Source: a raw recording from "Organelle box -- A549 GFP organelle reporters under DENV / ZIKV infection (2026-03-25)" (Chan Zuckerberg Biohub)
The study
Live A549 human lung adenocarcinoma cells, each well carrying one GFP-tagged organelle marker (NPM1, H2BC21, ACTB, SLC3A2 or G3BP1), were imaged in 3D every 6 h on a spinning-disk confocal. Conditions were Dengue virus, Zika virus and two uninfected wells. The collection allows organelles and cell shape to be compared with and without infection.

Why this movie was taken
It is one uninfected control field, from well B2; nobody chose it for what it shows. Left: GFP-tagged H2BC21, a chromatin marker, as the archive's maximum projection, which may not span the whole cell depth. Right: label-free phase of the same field, a single plane reconstructed from brightfield. Scale 0.353 µm per pixel. There are only 4 frames, at 0, 6, 12 and 18 h after the first; no virus was added to this well. Fluorescence has fixed contrast and gamma 0.7, and the brightest parts can saturate. Bleaching, drift and focus are not corrected. Cells can move, divide or detach unseen between frames, so identities may not be traceable.

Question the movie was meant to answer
In uninfected cells, what do the chromatin, nuclear shape, cell number and cell shape look like at each time point, and what, if anything, changes over 18 h?

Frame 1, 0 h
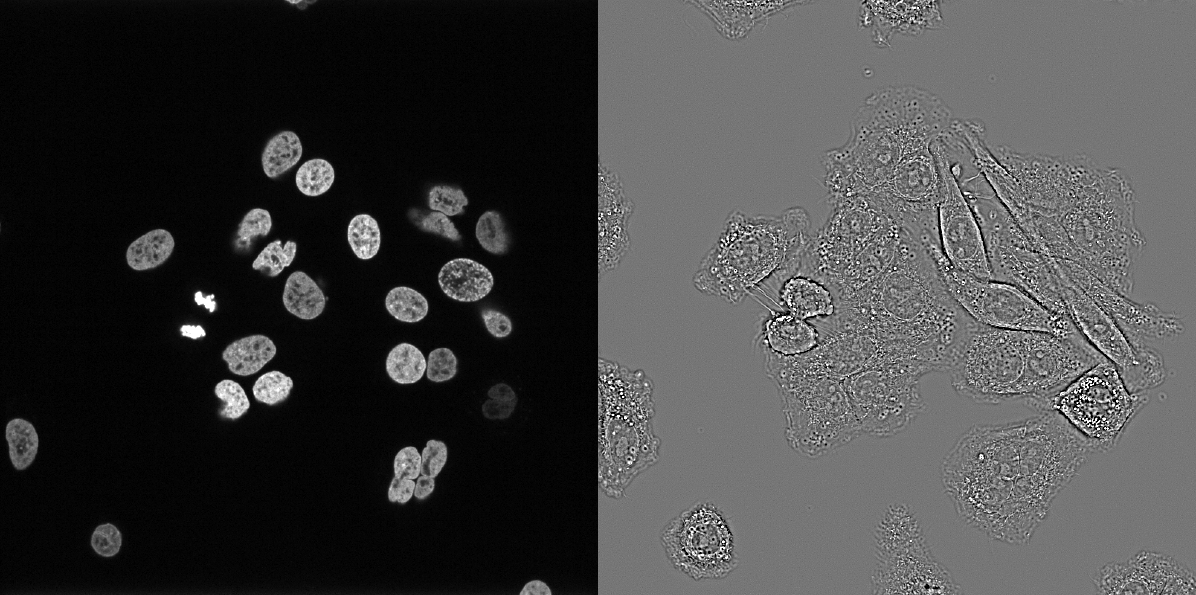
A549 cells are epithelial lung tumour cells that spread on the substrate and divide in loose islands. H2BC21 is a core histone H2B that wraps DNA into nucleosomes, so its GFP tag reports where chromatin lies and how tightly it is packed. Interphase chromatin stays open for transcription; in mitosis it condenses into chromosomes that the spindle separates. With no virus added, this well shows the growth, division and nuclear variation against which Dengue or Zika effects would be judged.

The population is proliferating. About two dozen nuclei or nuclear groups are present, most of them interphase, with finely textured chromatin around dark holes that are mainly nucleoli. One division is nearly complete: two compact, saturating chromosome masses sit about 12 µm apart, each in its own rounded cell, which fits late anaphase or telophase with the furrow deeply ingressed. Thin retraction fibres still tether the pair to a neighbour.

Nuclear shape already varies without infection. Several nuclei are notched, and one broad cell holds four abutting nuclei or lobes, probably from an earlier faulty division. One nucleus has unusually granular chromatin, perhaps approaching prophase. Most cells are flat, but spindle-shaped cells run across the island. A compact, granular cell at its edge has two closely apposed nuclear halves, binucleate or deeply cleft, with several-fold less H2B signal than its neighbours. Low expression of the tag, or a nucleus lying outside the projected depth, could explain this.

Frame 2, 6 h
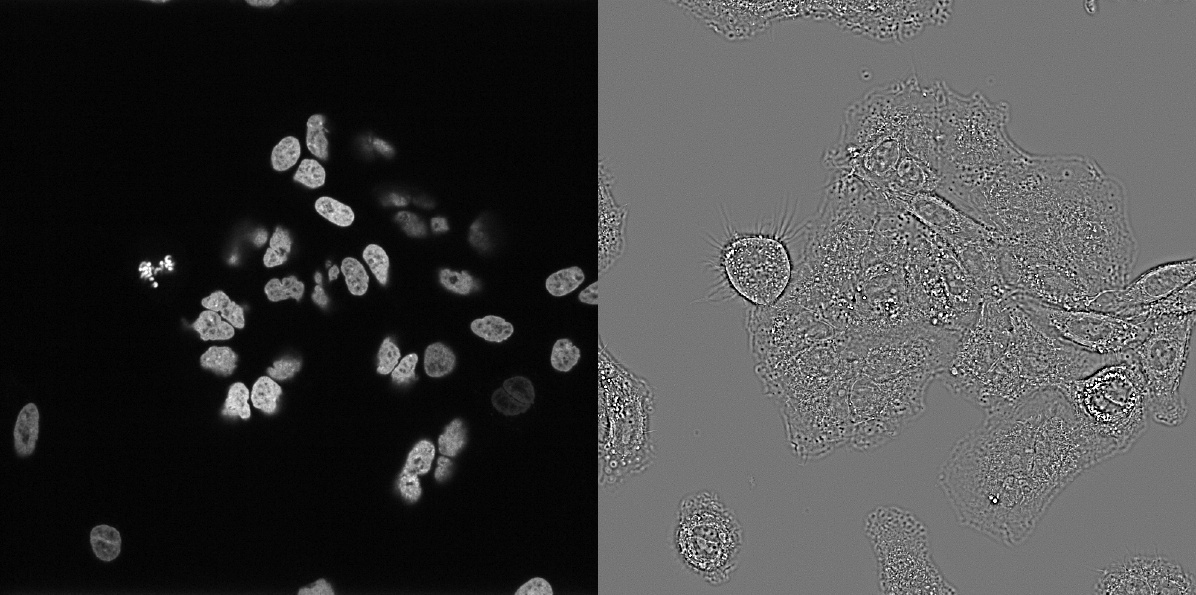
Several cells have divided since 0 h, and the island is still cycling. The telophase pair has finished dividing. No rounded pair remains, and beside its old site two lobed nuclei with decondensed chromatin lie close together, probably the re-spread daughters. At the island edge, the neighbour they were tethered to has probably entered mitosis, since a rounded cell with radiating retraction fibres now sits there. Its saturating chromatin forms scattered clumps rather than a plate, suggesting prometaphase or faulty alignment; the smooth, unblebbed outline argues against apoptosis.

More nuclear profiles are visible, and at least two divisions were probably missed between frames. One large oval nucleus below the old telophase site has been replaced by two smaller nuclei flanking its position, which together hold most of its H2B signal. Two small nuclei also lie where one large round nucleus was. The granular nucleus is no longer recognisable, so prophase remains unproven. Small chromatin bodies within the island resemble micronuclei or fragments, which missegregation could produce.

Nuclear profiles look smaller and more irregular overall, with median area down from about 160 to 110 µm². New daughters contribute, but several nuclei are blurred and only partly captured in depth, and other uninfected fields show a similar dip at this time, so this is not clear evidence of shrinkage.

The four-part nuclear cluster persists in one broad cell, now drawn out into two pairs. The compact granular cell also survives, with a straight cleft between its two nuclear halves. Spindle-shaped cells now lie at the island's far edge, having moved there or entered the field.

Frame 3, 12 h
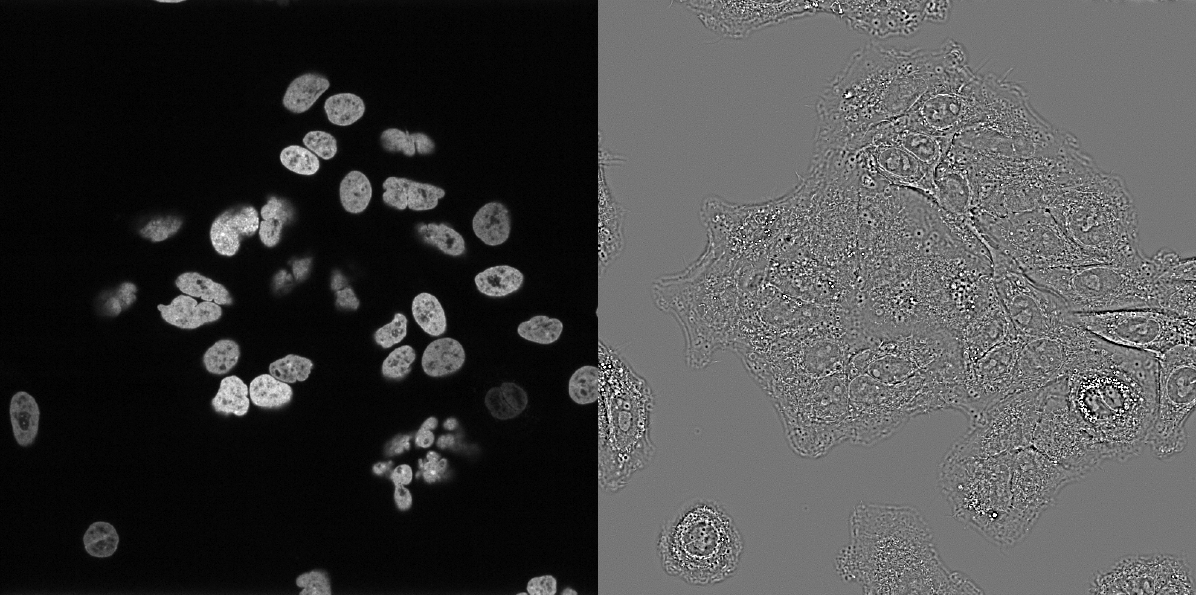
The island is still spreading, and both unusual cells seen at 6 h have probably been through mitosis. The rounded edge cell is gone. Flat lamella now covers its site, with two dim, decondensed nuclei on either side, probably its daughters, so the scattered chromosomes did not cause a lasting arrest. No rounded mitotic cell remains.

The four-part nuclear cluster has been replaced by about ten small chromatin bodies in roughly four groups, holding much the same total H2B signal as before. Its once-broad cell is now crossed by a boundary that separates upper from lower groups, with a branch between the two lower ones, so it probably divided into three or more cells. That suggests a multipolar mitosis in which missegregated chromosomes were enclosed in separate small nuclei. In HeLa, nearly all binucleate cells form tri- or tetrapolar spindles that yield three or four daughters (PMC6721694). Apoptotic fragmentation is less likely, since the bodies are not uniformly condensed and the cells remain flat and unblebbed.

Many other nuclei look larger, smoother and rounder. Interphase growth after division would do this, but nuclei that were blurred at 6 h are sharp again, so fuller capture explains part of it. One large kidney-shaped nucleus has bright, granular chromatin and at least twice the H2B signal of many neighbours, which fits replicated DNA in late G2 or early prophase. The compact granular cell persists undivided.

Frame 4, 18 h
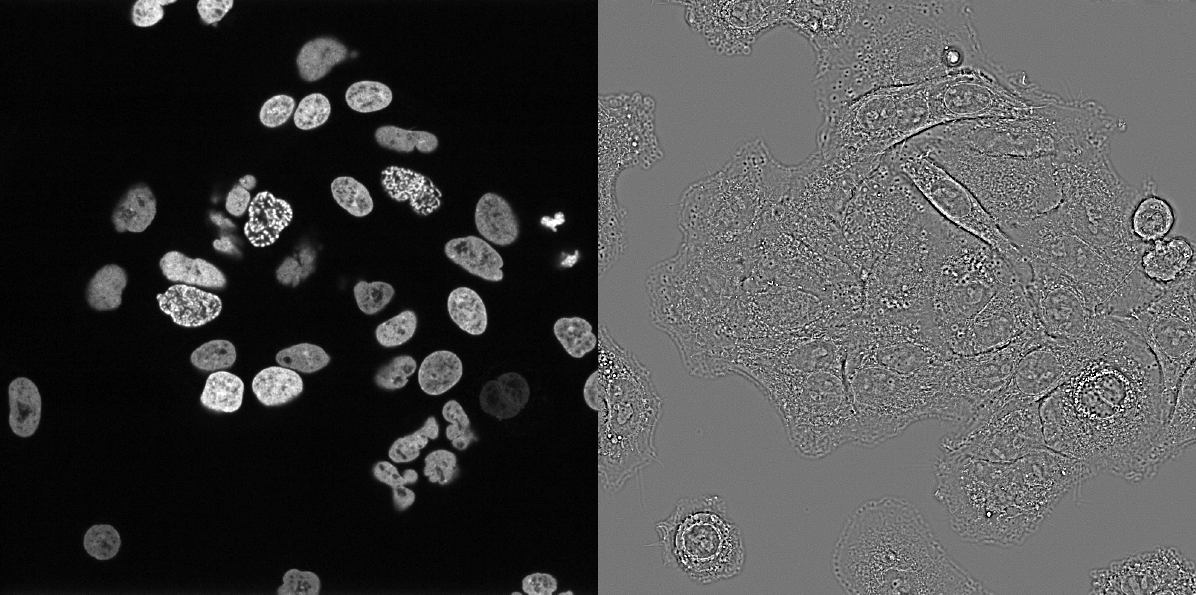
A wave of mitotic entry is the main change. Three nuclei have condensed their chromatin into bright threads and granules while keeping a nuclear outline, which fits late prophase, before the envelope breaks down. One is probably the kidney-shaped nucleus suspected at 12 h, whose H2B signal it matches; the other two sit where lobed interphase nuclei lay. Prophase is usually brief, so three at once may mean chance or partial synchrony.

Beside the first prophase nucleus lies a new cluster of one small nucleus and several chromatin bodies, where the kidney's lobed neighbour probably was. Its signal is close to that neighbour's, so the lobed nucleus may have fragmented, with or without a mitosis.

At the island's edge, two rounded cells each hold a compact, saturating chromosome mass about 15 µm apart, probably telophase sisters. Polar blebbing is common in cytokinesis, but clumpy chromatin and one cell's bumpy outline leave apoptosis possible.

The group fragmented at 12 h now shows fewer, larger, lobed nuclei with decondensed chromatin in flat, separately bounded cells, and its total H2B signal has risen, supporting survival after faulty division; swelling, fusion or changed overlap could explain the lower count. The compact granular cell is spread in a broad lamella, its paired nuclear halves larger but still dim.

The island has also met cells from the top of the field, closing the gap between them, so some nuclei new to view moved in rather than arose by division. Over 18 h, then, uninfected cells keep dividing and spreading, and lobed nuclei, small chromatin bodies and condensed chromatin all occur without virus.

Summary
A549 cells grow as a flat epithelial island, replicating their chromatin in interphase and condensing it for division. H2BC21 shows that cycle through chromatin packing. At 0 h most nuclei were in interphase, and one pair was in late anaphase or telophase. By 6 h that pair had probably re-spread with lobed nuclei, at least two other nuclei had probably divided unseen, and a rounded edge cell held scattered, condensed chromosomes. By 12 h the edge cell had probably divided, and flat lamella covered its site. A cell with four abutting nuclei or lobes had become three or more bounded cells holding about ten small bodies, probably after multipolar division. At 18 h three nuclei looked prophase-like, another lobed nucleus had probably fragmented, and two rounded cells, probably telophase sisters, appeared at the edge, although apoptosis is not excluded there. The earlier fragmented group now showed fewer, larger, lobed nuclei. Through it all, the island enlarged by division and spreading, and by 18 h it had met cells moving in from the top of the field.

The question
Partly answered. All four frames show mainly decondensed, textured chromatin with nucleolar holes, in oval, notched or lobed nuclei. Small bodies are most obvious at 12 h and prophase-like condensation at 18 h. Nuclear profiles look smallest and most irregular at 6 h (median about 110 µm², against 150–165 at other times), but other uninfected fields dip then too and several nuclei are blurred, so incomplete capture in depth is part of the cause. Nuclear profiles rise from roughly 25 to 40, but clusters, fragments, overlap, focus and migration prevent an exact cell count or growth rate. Most cells stay flat; spindle-shaped cells are prominent at 0 h and fewer by 18 h, while rounded cells accompany condensed chromatin at 0, 6 and 18 h. No widespread death is visible. One field cannot show how typical this is, and 6 h gaps miss most mitoses.

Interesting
1. One prophase-like nucleus at 18 h lies where a telophase daughter from 0 h probably settled, which could mean a cycle of about 18 h. Its neighbour, the possible sister, is still in interphase but carries nearly the same H2B signal, more than twice that of nuclei probably born by 6 h. It may therefore be in G2, only slightly behind. Confidence is low, because identity is inferred from position. Imaging every 5–10 min with a FUCCI reporter would test it, and would show whether the three prophase-like nuclei proceed or stall.

2. The cell with four nuclei or lobes apparently divided into three or more cells with fragmented nuclei, and its descendants survived to 18 h. Extra centrosomes and multipolar division could explain this. Fragmentation and new boundaries are clear; their cause is only moderately supported. Live tubulin, centrin and lamin markers would distinguish faulty mitosis from interphase fragmentation, and would show whether the micronuclei later fuse.

3. The compact granular cell keeps two dim nuclear halves, split by a straight cleft, in every frame; they enlarge and the cell spreads without visible division. It could be binucleate, slow-cycling, senescent or a low expresser of the tag; nuclear height could also dim it. Persistence is fairly certain, mechanism is not. Full z-stacks, DNA dye, EdU and senescence-associated β-galactosidase would separate these.

